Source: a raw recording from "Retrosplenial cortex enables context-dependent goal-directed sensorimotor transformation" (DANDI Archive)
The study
Thirsty head-fixed mice learn to lick for water within 1 s of a 3 ms single-whisker deflection, but only while one of two background noises plays (alternating every 20 trials); licking after a tone is always rewarded. The authors ask how context changes the flow of cortical activity from sensation to movement.

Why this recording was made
It is one of many widefield sessions, not chosen for what it shows. Awake female mouse PB187 (line inferred), left dorsal cortex through cleared skull, jRGECO1a: brighter means more neuronal population calcium, though blood volume also alters brightness. No laser is listed. One dF/F panel, -2.1% (black) to +9.6% (white), each pixel's 25th percentile subtracted, no haemodynamic, motion or bleaching correction. Anterior right, lateral up, midline along the bottom; top right corner is outside the brain and can flicker. Single cells are not resolved. 0-29.85 s, 200 frames, 15 raw frames averaged each (0.15 s); pixels 27.8 µm. Pink noise (whisker rewarded). Whisker deflections at 2.9 and 16.0 s; first licks ~4.1 and ~16.7 s, both with water; other movements not listed. Approximate atlas positions (x from left, y from top, %): whisker S1 (36,42), whisker S2 (34,26), auditory (26,18), tongue/jaw S1 (61,41), tongue/jaw M1 (74,52), anterolateral motor (80,66), whisker M1/M2 (70,81), retrosplenial (43,90).

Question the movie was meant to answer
Where and when does cortical brightness change, if at all, around whisker deflections and licking, and at other times?

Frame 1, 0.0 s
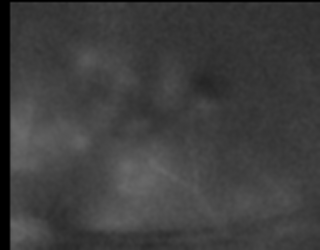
The left dorsal cortex of an awake, thirsty mouse is in an ongoing, unevenly active state before any whisker stimulus. Its sensory, retrosplenial and motor areas are linked by long-range axons. When neurons fire, calcium enters through voltage-gated channels and jRGECO1a brightens, so each point sums many cell bodies and much neuropil, with indicator kinetics outlasting the spikes.

From other work, a whisker deflection travels through brainstem and thalamus to whisker S1 and S2 and then reaches whisker motor cortex, while licking engages tongue/jaw sensory and motor areas. Pink noise is already playing, the context in which whisker-evoked licks earn water, so the experiment asks how that context shapes the path from touch to tongue movement.

Now, cortex medial to whisker S1, probably limb/trunk or parietal territory, and posterior cortex, probably visual, sit modestly above their own low baselines. Weaker patches lie near auditory cortex and whisker S2. Whisker S1 and the tongue/jaw areas are comparatively dim, with no focal sensory or licking-like pattern. This patchwork could reflect spontaneous activity, arousal or unlisted movement; uncorrected blood volume may also contribute, and the thin oblique streak in medial cortex is probably a vessel.

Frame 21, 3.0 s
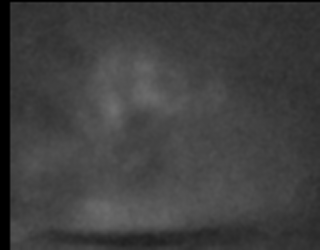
Whisker S1 and S2 are probably answering the deflection delivered about 0.1 s earlier. Both stay flat until just before the touch, then rise together within one frame, S1 by about 2.2% and S2 by 1.8% against 0.7% for the whole cortex. This is the largest jump in either area so far, and the steepest part of the S1 rise falls on its atlas position. In other work, touch of one whisker evokes these same two foci, absent in mice with a calcium-insensitive protein (PMC8285666). Cortex near whisker motor cortex also rises, by 1.7%, but inside a wider medial rise. The face patches just anterior to S1 were already active, so they need not be part of the response.

Beforehand, activity kept reorganising: limb/trunk and medial frontal cortex flared at 0.15 s and faded by about 0.75 s, while posterolateral sensory cortex stayed intermittently active. Retrosplenial cortex sank deeply by 2.5 s, then rose sharply. Its onset relative to the deflection is unclear, and brain state, movement or blood near the midline may explain it. Tongue/jaw S1, weakly active just before touch, dips slightly while the rest of the cortex rises.

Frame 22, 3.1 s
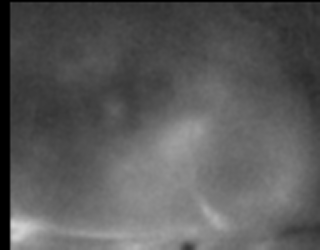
The cortex has shifted within about 0.15 s from patchy lateral sensory activity to a broad medial and frontal state, probably because the mouse began to move its body. The strongest cortical rise lies anteromedial to whisker S1, probably in limb S1 and adjoining motor cortex, and it extends into parietal, retrosplenial and frontal territory. In other work, movement engages these areas together through motor commands, limb feedback and arousal, and a touch can trigger such movement, but none is listed here and licking is still a second away.

Whisker S1 keeps only a small, weaker focus while the face patches anterior to it fade, so any touch response is brief and now overshadowed. Whisker motor cortex rises within the broad increase, without its own clear peak. The midline's abrupt switch from dark to bright and the sharp vessel-like streak suggest that brain displacement adds to the change, so its size and the lateral dimming are not purely neuronal.

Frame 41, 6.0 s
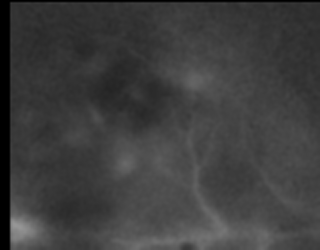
The orofacial sensorimotor network has probably been recruited for the lick. By 3.6 s, the broad limb and medial activity gives way to a band from just lateral to tongue/jaw S1, through tongue/jaw M1, to anterolateral motor cortex. Its lateral part peaks at about 4.2 s, around the first lick. The early rise fits motor preparation or jaw and tongue movement before spout contact; afterward, touch, water and further licking could add sensory feedback.

The motor part of the band fades first. A shrinking focus near tongue/jaw S1 outlasts it, and by 6.0 s only a weak remnant stays. Limb and trunk cortex, declining until about 4.7 s, surges again at 5.25 s to about 4%, almost as strongly as just after the touch, probably with another posture or limb movement; by 6.0 s a small focus medial to whisker S1 remains. Whisker S1 and S2 lie in a trough from about 5.0 to 5.8 s, but they only return to their own baseline, with the nearby minimum about 0.7% below it, so the trough mostly shows that this cortex is left out of the movement-related rise. Whisker motor cortex never forms a distinct peak. The strong midline and branching vessel signals are probably vascular or displacement effects.

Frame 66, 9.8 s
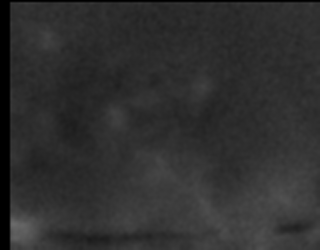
With no stimulus or listed lick, the cortex returns to shifting, self-generated activity, passing between sensory territories over about half a second each. Trunk or parietal cortex medial to whisker S1 broadens at 6.6 s and then fades. Face cortex anterior to whisker S1 becomes active by 7.1 s and peaks near 7.4 s at under 2%, perhaps from whisking, facial movement or spontaneous thalamocortical activity. Whisker S1 itself only flickers below 1%, slowly and weakly compared with its 2.2% jump after the touch, so this activity does not imitate that response.

By 8.6 s activity has moved into limb, parietal and medial frontal cortex while posterolateral cortex dims. At 8.7–8.9 s tongue/jaw S1 joins limb cortex briefly at about 2%, so a small mouth movement is possible, but anterolateral motor cortex stays near 1% and the full lick-related band does not re-form. By 9.2 s activity has narrowed to an oblique band, probably limb S1, which suggests another posture or limb movement. By 9.8 s only weak foci remain, including near whisker S1 and lateral to tongue/jaw S1, consistent with a quieter state.

The vessel signals fade over seconds and the midline turns from bright to dark, so slow blood or displacement recovery probably contributes to the overall dimming.

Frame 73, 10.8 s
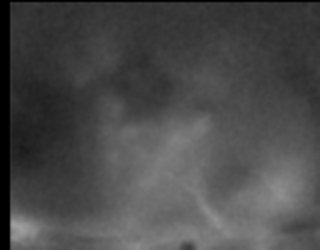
Limb and medial frontal cortex are recruited together in two pulses, with no stimulus delivered, so the quiet state at 9.8 s was brief. Limb, trunk and parietal territory brightens within about 0.15 s, along with a frontal focus anteromedial to the anterolateral motor area. Both weaken by 10.2–10.5 s, then rebound more strongly by 10.8 s. Shared motor drive and limb feedback during successive posture or limb movements would explain this; an arousal fluctuation is another possibility.

The oblique limb band ends near tongue/jaw S1 and M1, where a small focus flashes at 9.9 s, so slight mouth movement cannot be excluded, but the full lick-related band does not re-form. Whisker S1 joins the second pulse, rising by about 1.7% at 10.65 s, its largest change without a deflection so far; whisker movement at the start of a body movement could cause that. Posterolateral cortex, probably visual, stays dark, echoing 8.6 s.

The vessel streak stays prominent between pulses and the midline brightens again, so blood or displacement probably adds to the broad rise.

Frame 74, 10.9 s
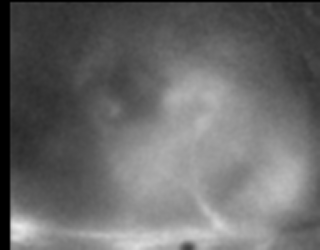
The movement-related state has spread into the orofacial network within one 0.15 s frame, with no stimulus delivered. Tongue/jaw S1 and the cortex just lateral to it, barely active at 10.8 s, now nearly match the limb and frontal regions. Signal continues through tongue/jaw M1 toward anterolateral motor cortex. This resembles the lick-related band near 4 s, but limb/trunk and medial frontal cortex brighten along with it, so the mouse is probably making a combined body and mouth movement, perhaps an unlisted spontaneous lick or chewing. Limb and frontal activity came first, though one frame cannot show whether it drove the orofacial response, and arousal could recruit all of them.

Whisker S1 holds only a small, weak focus and posterolateral cortex stays dim, so the recruitment is regional. Whisker motor cortex rises without its own peak, beside a relatively dim zone posteromedial to anterolateral motor cortex. The midline and vessel streak brighten simultaneously, so displacement or blood probably inflates the rise.

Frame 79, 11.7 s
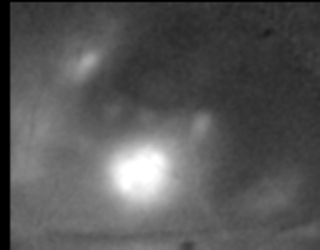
Activity collapses from the broad body-and-mouth state into one very strong focus medial to whisker S1, probably hindlimb or trunk S1. The oblique limb band brightens at 11.1 s, then its posteromedial end surges within about 0.3 s and exceeds the display ceiling by 11.4 s, so its true peak and early decline are hidden. Concentrated touch or proprioceptive input from a kick or posture shift would explain this, but the movement is a guess. Displacement or midline blood is unlikely to dominate, because the vessel streak and midline fade while the focus persists.

Orofacial and frontal areas fade by 11.4–11.7 s, leaving a small spot just medial to tongue/jaw S1, perhaps forelimb cortex, and a weak frontal remnant. A narrow patch between auditory cortex and S2 strengthens from 11.3 s, possibly S2's body map or a response to self-made sound. Posterior, probably visual, cortex brightens from 11.4 s, so its earlier opposition to limb cortex is not fixed. Whisker S1 shows only a weak spot.

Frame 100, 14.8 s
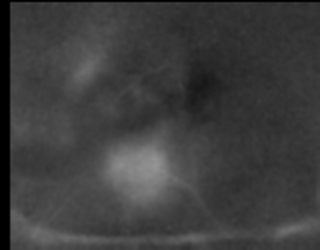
Hindlimb or trunk S1 stays engaged for about three seconds, and renewed firing, rather than slow indicator decay alone, probably maintains it: the focus weakens from 12.1 s, then regains the display ceiling at about 14.0–14.1 s. Activity fills the gap to the small spot medial to tongue/jaw S1 by 12.3 s, supporting the guess that this is forelimb cortex. Sustained touch and proprioceptive input during grooming, stepping or a held posture could recruit both, although no such movement is listed.

Meanwhile, face cortex anterior to whisker S1 sinks to its own baseline from about 11.9 s, perhaps through reduced drive, inhibition or blood changes; the dip later narrows to just lateral to tongue/jaw S1. The auditory/S2 patch strengthens until about 12.4 s, wanes by 13.2 s and recovers near 14 s, without a tone.

Vessels sharpen from 12.9 s, and the midline climbs steeply from 13.7 s to about 6% as they peak near 14 s, so blood or displacement inflates the late rebound. Between 14.4 and 14.8 s the forelimb extension vanishes and the main focus loses about half its signal along with the vessels and the wider cortex, suggesting the movement ended. Whisker S1 is quiet about a second before the next deflection.

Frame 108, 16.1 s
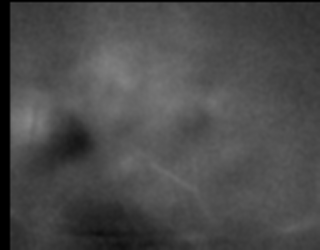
Whisker S1 and S2 are probably responding to the second deflection, about 0.1 s earlier, although the touch arrives during a change of state already under way. Between 15.9 and 16.1 s, S1 jumps from about 0.5 to 2.9% and S2 from 1.1 to 3.5%, a steeper rise than either has shown since the first deflection, against 0.6% for the cortex as a whole. The rise has two foci, at the approximate S1 and S2 positions, as after the first touch. It merges with face cortex that had already brightened from 15.6 s, which hides S1 as a separate peak. S1 itself was quiet until the touch, so a continuing spontaneous rise is less likely than thalamic input.

Hindlimb or trunk S1 nearly falls silent by 15.3 s, rebounds weakly, then fades, probably as limb input ends. Retrosplenial cortex drops abruptly by 15.3 s and partly recovers; posterior, probably visual, cortex next splits into an active far-posterior patch and a deep dip. Reduced drive or inhibition could explain the dips, though the midline fades too, so displacement or blood may add. A diffuse rise and a tongue/jaw S1 focus appear by 15.9 s, before touch, suggesting arousal or mouth movement. That focus shrinks by 16.1 s, so it is not yet the rewarded lick.

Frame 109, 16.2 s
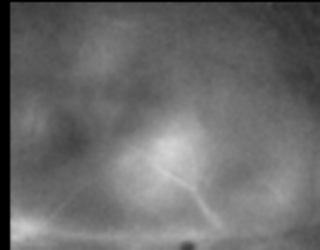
Limb cortex and medial frontal cortex are recruited abruptly about 0.2 s after the deflection, probably because the touch triggers a body movement or arousal response before the lick. Within one frame, a strong rise fills limb and trunk S1 anteromedial to whisker S1, and a weaker one appears in medial frontal cortex anterior to the whisker motor area. The same pattern followed the first deflection at a similar delay, and in two other recordings of this mouse it followed all three deflections within 0.1–0.4 s, so a link to touch is likely. In other work, the broad rise that follows a whisker touch largely reflects movements preparing the lick (PMC8285666). Limb and frontal cortex also rose together without a stimulus near 10 s, so the pattern is not specific to touch.

Whisker S1 and S2 hold the level they reached one frame earlier, with the S2 patch extending laterally, but the wider cortex has now caught up and they no longer stand out. Face cortex between whisker and tongue/jaw S1 falls, as it did at this point after the first touch. Tongue/jaw and anterolateral motor cortex share only the diffuse rise, with no lick-related band about half a second before the lick.

Retrosplenial cortex switches from dark to bright as the midline and branching vessel sharpen, so displacement or blood probably inflates the medial change.

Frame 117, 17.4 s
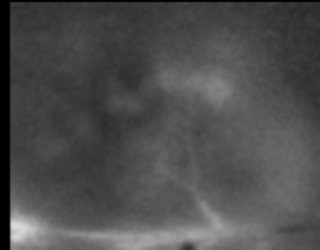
The mouse passes from a strong body-related state into the rewarded lick. Limb and trunk S1 surges past the display ceiling by 16.4 s, its peak shifts posteromedially by 16.6 s, and it collapses by 17.2 s. That sequence fits changing limb or trunk feedback during a brief posture movement, although the vessel and midline brighten too, so blood or displacement adds.

A focus near tongue/jaw S1 separates from the diffuse rise by 16.4–16.5 s, before the lick at about 16.7 s, probably with jaw or tongue preparation. It outlasts limb activity as a focus just anterolateral to tongue/jaw S1 with a posterior extension, consistent with feedback from licking and water. A broad rise of about 4–5% arcs through frontal cortex, including the anterolateral motor area, until about 16.7 s and then fades; whisker motor cortex forms no distinct peak.

The auditory/S2 strip sharpens, then fades. Whisker S1 falls from about 2% to near its own baseline by 17.1 s while its neighbours stay active, so the dark zone around it is mainly contrast, as after the first lick, and need not mean suppressed firing. By 17.4 s a faint whisker S1 focus re-emerges.

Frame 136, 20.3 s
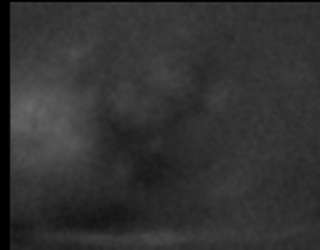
The cortex winds down from the rewarded lick through a last mouth and body phase, then enters a quieter state centred on posterior and whisker-related sensory cortex. Activity near tongue/jaw S1 sags at 17.6 s but recovers to 2–3% from 17.7 to 18.3 s, consistent with further licking or water handling, and fades over the next second. Meanwhile limb, trunk or parietal cortex medial to whisker S1 rises until about 18.3 s, suggesting another posture adjustment. A patch near auditory cortex flares briefly then, although no tone is listed.

By 19.4 s limb activity has gone, and the dark zone around whisker S1 gives way to small foci. These become a clear patch anterolateral to whisker S1, probably face cortex, of about 2.5% at 19.95–20.1 s, which is gone by 20.25 s, without a deflection; spontaneous thalamocortical activity, whisking or facial movement could explain it. From 19.5 s posterior, probably visual, cortex brightens and spreads, while retrosplenial cortex dips near 19.7 s and again at 20.3 s, with parietal or limb cortex slightly dark by then. Reduced movement drive or inhibition could produce this split. Vessels and midline fade from 18.3 s onward, so blood or displacement recovery probably deepens the medial dimming.

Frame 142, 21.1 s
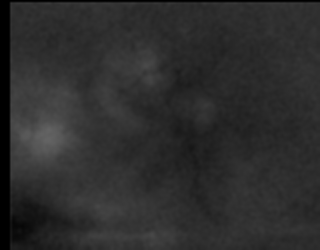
The cortex stays in its quieter, posterior-weighted state, and a brief spontaneous wave crosses the whisker and face territory with no deflection listed. Small foci near whisker S1 at 20.4 s spread into a patch by 20.6 s, then concentrate anterolateral to whisker S1 at 20.7 s, with a weaker extension toward tongue/jaw S1. This breaks into shrinking foci by 21.1 s, including one beside tongue/jaw S1. Spontaneous thalamocortical firing, whisking or slight facial movement could drive it. With frontal motor cortex showing no matching rise, a lick is less likely. Cortex medial to whisker S1 dips around 20.9–21.0 s and then partly recovers, possibly through local inhibition.

Posterior, probably visual, cortex stays active for the whole interval but contracts from a broad area to a compact focus by 21.0–21.1 s, so firing is probably becoming confined to part of the map. Retrosplenial darkening retreats to the far posterior margin, where it dips again at 21.1 s; blood volume may contribute there.

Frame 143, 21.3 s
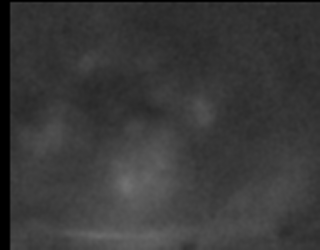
The cortex leaves its quieter, posterior-weighted state within one 0.15 s frame and re-enters the medial, body-related pattern, probably because the mouse begins an unlisted posture or limb movement. Trunk, limb or parietal cortex medial to whisker S1, near its baseline at 21.1 s, now carries a broad rise that is strongest posteromedially, and medial frontal cortex brightens weakly with it. Motor drive, limb feedback or arousal could recruit both.

Posterior, probably visual, cortex loses its compact focus at the same time, while the foci around whisker S1 fade. The spot beside tongue/jaw S1 persists and strengthens slightly, so a small mouth movement is possible, but no lick-related band forms.

Retrosplenial cortex switches from dark to intermediate as the midline brightens, so displacement or blood probably adds to the medial change. This rise is about 2%, weaker than the roughly 3% steps that followed both deflections, and no S1–S2 response precedes it. The pattern therefore probably marks movement or arousal in general, which a touch can set off but is not needed for.

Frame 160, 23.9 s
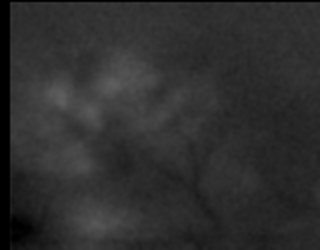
Body-related activity lasts under a second, and the cortex returns to a posterior-weighted state led by whisker and face cortex, with no deflection listed. Trunk, limb or parietal cortex dims by 21.8 s and goes quiet by 22.2 s, probably as the movement ends. Face cortex just anterior to whisker S1 lights up by 21.9 s, peaks near 22.05 s, fades at 22.2 s, and returns as a strong patch by 22.5 s. The peak then relocates to the S1/S2 border at about 22.9 s and anterolateral to whisker S1 by 23.25 s. Whisker S1 itself stays near 1% and changes gradually, unlike after the deflections. A faint patch in frontal cortex lateral to the approximate whisker motor position accompanies the activity; together they could reflect whisking, but spontaneous thalamocortical firing also fits.

Posterior, probably visual, cortex dips deeply but briefly at 22.5 s, perhaps through inhibition or withdrawn drive, then recovers. By 23.9 s the single focus has broken into several across whisker, lateral and visual territory, while retrosplenial cortex brightens intermittently. Because the midline fades then, simple displacement is a less likely cause. Anterolateral motor cortex stays quiet, arguing against licking.

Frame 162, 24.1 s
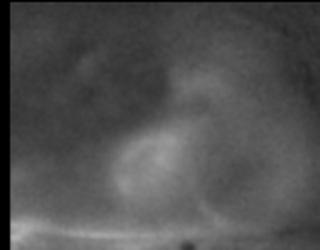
The cortex flips within about 0.3 s from whisker- and posterior-weighted activity into a combined body and mouth state, with no deflection or lick listed. By 24.0 s an oblique band, probably limb S1, is rising as the whisker, lateral and visual foci fade. By 24.1 s it has strengthened and spread posteromedially into trunk or parietal cortex, as expected if limb input and motor drive recruit the body map during a posture change.

Cortex just lateral to tongue/jaw S1 rises over the same two frames, and a weaker frontal arc runs near and anterior to anterolateral motor cortex. This resembles 10.9 s and suggests mouth movement or an unlisted lick, although arousal could recruit all these areas. Whisker motor cortex again borders a relatively dim zone. Whisker S1 is quiet, and face cortex anterior to it forms a sharply bounded trough, perhaps through inhibition or withdrawn drive.

Retrosplenial cortex had brightened earlier, but the midline and far posterior margin now sharpen abruptly, so displacement or blood probably inflates the medial rise.

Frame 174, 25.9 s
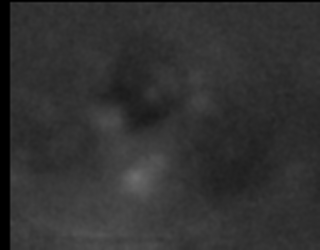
The cortex probably runs through a mouth-movement episode of about a second, perhaps unlisted licking, without a deflection. From 24.4 to 25.4 s the focus just lateral to tongue/jaw S1 stays above 4%, and an arc links it through tongue/jaw M1 to anterolateral motor cortex. This closely resembles the band at the 4.1 s lick, so motor drive plus jaw and tongue feedback would explain it, although arousal could contribute.

Limb S1 first concentrates toward its anterolateral end, probably forelimb, is weakest near 25.0 s, and rebounds at 25.2 and again at 25.5 s. The orofacial band then collapses within about 0.3 s, while a posteromedial focus, probably hindlimb or trunk S1, persists and shrinks by 25.9 s, suggesting a final posture adjustment.

Cortex around whisker S1 and adjoining face S1 lies in a trough from 25.4 s, at or about 0.7% below its own baseline, as after both rewarded licks it had returned to baseline. Exclusion from the movement-related rise would explain most of that contrast; inhibition, withdrawn drive or blood changes could deepen it. Midline and vessels fade by 25.6–25.9 s, so displacement or blood recovery probably adds to the wider dimming.

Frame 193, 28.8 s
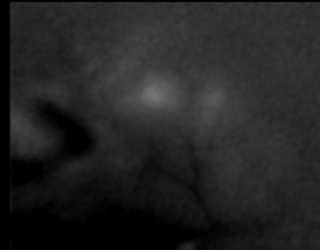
The cortex returns to its quieter, posterior-weighted state, with separate sensory territories switching on and off without a listed stimulus. As the last limb focus fades, a patch just anterolateral to whisker S1 replaces the trough by 26.4 s, fades by 27.0 s, flashes again at 27.3 s and is gone by 27.6 s. Retrosplenial cortex brightens briefly near 26.7–26.9 s, then posterior, probably visual, cortex takes over and holds until about 28.2 s.

Retrosplenial cortex plunges to the display floor at 27.6 s, partly recovers, and plunges again by 28.4 s, staying there through 28.8 s. At 28.5 s visual cortex flips within one frame from active to a deep dip; by 28.8 s a small far-posterior patch has re-formed, bordered by a dark crescent, resembling the split before the second deflection. A local fall in firing, through withdrawn drive or inhibition, would suit such abrupt, regional dips. The darkened branching vessels and midline mean that blood or displacement probably deepens the medial loss.

From 28.5 s face cortex anterolateral to whisker S1 and a weaker spot near tongue/jaw S1 rise together, perhaps with facial movement or spontaneous thalamocortical firing; quiet frontal motor cortex argues against licking.

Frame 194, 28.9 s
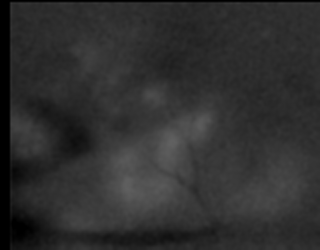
The cortex leaves its quieter state within one 0.15 s frame and re-enters the medial, body-related pattern, probably because another unlisted posture or limb movement begins; no deflection was delivered. Trunk or parietal cortex medial to whisker S1 brightens broadly but modestly, with two further foci along the oblique limb band, probably limb S1. A diffuse rise appears in medial frontal cortex anterior to the approximate whisker motor position. Motor drive, limb feedback or arousal could recruit all of these, as at 21.3 s.

Face cortex anterolateral to whisker S1 fades to a small spot. The weak spot near tongue/jaw S1 gives way to a focus slightly more medial, perhaps forelimb cortex, and no lick-related band forms. The far-posterior visual patch persists, and the dark crescent around it becomes shallower.

Retrosplenial cortex recovers from below the display floor, though a strip near the midline stays dark. Displacement or blood may add to this medial rise, but the branching vessel stays dark while cortex on both sides brightens, so renewed firing probably contributes.

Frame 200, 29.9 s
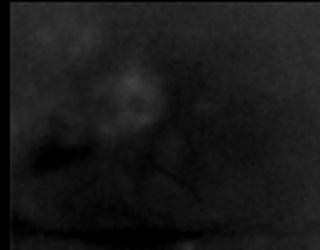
The body-related state proves brief, and within about a second activity passes from trunk and limb cortex to mouth cortex, then to whisker and face cortex, with no deflection or lick listed. Trunk or parietal cortex peaks posteromedially at 29.1 s and collapses by 29.3 s, probably as the movement ends. A focus just anterolateral to tongue/jaw S1 then appears, stretches posteriorly by 29.4 s and is nearly gone by 29.6 s. Anterolateral motor cortex does not join it, so slight jaw or facial movement fits better than a lick.

Whisker and adjoining face S1 reverse from a trough at 29.3 s to small foci by 29.6–29.7 s, then a weak, ring-like patch by 29.9 s, perhaps from whisking or spontaneous thalamocortical firing. The change is small and gradual beside the jumps that followed the deflections.

Posterior, probably visual, cortex regains a broad patch at 29.6 s, but by 29.9 s a deep dip has replaced part of it. Retrosplenial cortex reaches the display floor at 29.6–29.7 s and barely recovers. Withdrawn drive or inhibition could explain these dips, but the whole dorsal cortex has sunk about 1% below baseline and the midline is dark, so blood or displacement probably contributes.

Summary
Dorsal cortex links touch to action through connected sensory and motor areas; neuronal calcium entry brightens jRGECO1a, although blood and displacement also alter the signal. In this thirsty mouse, cortex alternated between quieter states with shifting whisker, face or posterior foci and broad states led by limb and trunk cortex, probably during body movement. After both deflections (2.9 and 16.0 s), whisker S1 and S2 jumped together within one frame, by about 2% each, and limb, trunk and medial frontal cortex surged one frame later (3.1 and 16.2 s). A band from tongue/jaw S1 to anterolateral motor cortex stood out by 3.6 s and peaked around the first lick; a tongue/jaw focus emerged by 16.4–16.5 s before the second. Without listed events, limb and orofacial areas rose at 10.8–11.1 s, and hindlimb or trunk S1 stayed active from about 11.4 to 14.8 s. Similar body and mouth patterns recurred at 24.1–25.4 s, and the movie ended dim, with a weak ring-like patch in whisker and face cortex.

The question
The movie answers most of it. Touch: S1 and S2 rise in the first full frame after each deflection. These are the two largest one-frame changes of the whole clip in both areas, and no other part of cortex has its two largest changes, relative to the cortical mean, at those two moments. Whisker S1 and face cortex also become active without deflections (for example 7.4, 10.7, 20.0 and 22.5 s), but more slowly, more weakly or centred more anteriorly. Other recordings of this mouse show the same S1–S2 signal after touch; a tdTomato mouse shows none. Before licking: limb and medial frontal cortex rise at 3.1 and 16.2 s; tongue/jaw cortex stands out by 3.6 and 16.4–16.5 s and outlasts each first lick. Other times: comparable body or mouth patterns occur at 10.8–14.8, 21.3, 24.1–25.4 and 28.9 s with no listed event. Near whisker motor cortex there is a small extra rise with each touch, but no distinct peak. Two trials in one context, 0.15 s averaging and uncorrected blood and motion cannot establish causal flow or a context effect.

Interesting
1. Limb and medial frontal cortex surge within about 0.4 s of both touches, well before the lick, and did so after all three deflections in two other recordings of this mouse. Touch may trigger a body movement or arousal that precedes licking. I am fairly sure of the timing, but not of the cause, because the pattern also arises without touch. Body video, and the same deflection when the mouse is sated, would test it.

2. Hindlimb or trunk S1 stays active for about three seconds (11.4–14.8 s), outlasting the orofacial signal. Sustained limb feedback during grooming or a held posture could maintain it. I am moderately confident that firing contributes, because the focus holds while vessels are faint near 12 s; its late rebound near 14 s coincides with a vessel and midline surge and is less certain. Body video and limb-nerve block would test it.

3. Tongue/jaw S1 dips by about 0.4–0.5% in the same frame in which S1 and S2 respond to each touch, while the rest of the cortex rises. In other work, whisker touch briefly suppresses orofacial cortex in mice trained to delay licking (PMC8285666). My confidence is low: both dips interrupt spontaneous activity, and other recordings of this mouse show no clear dip. Averaging many trials, sorted by context and by tongue/jaw activity before touch, would test it.

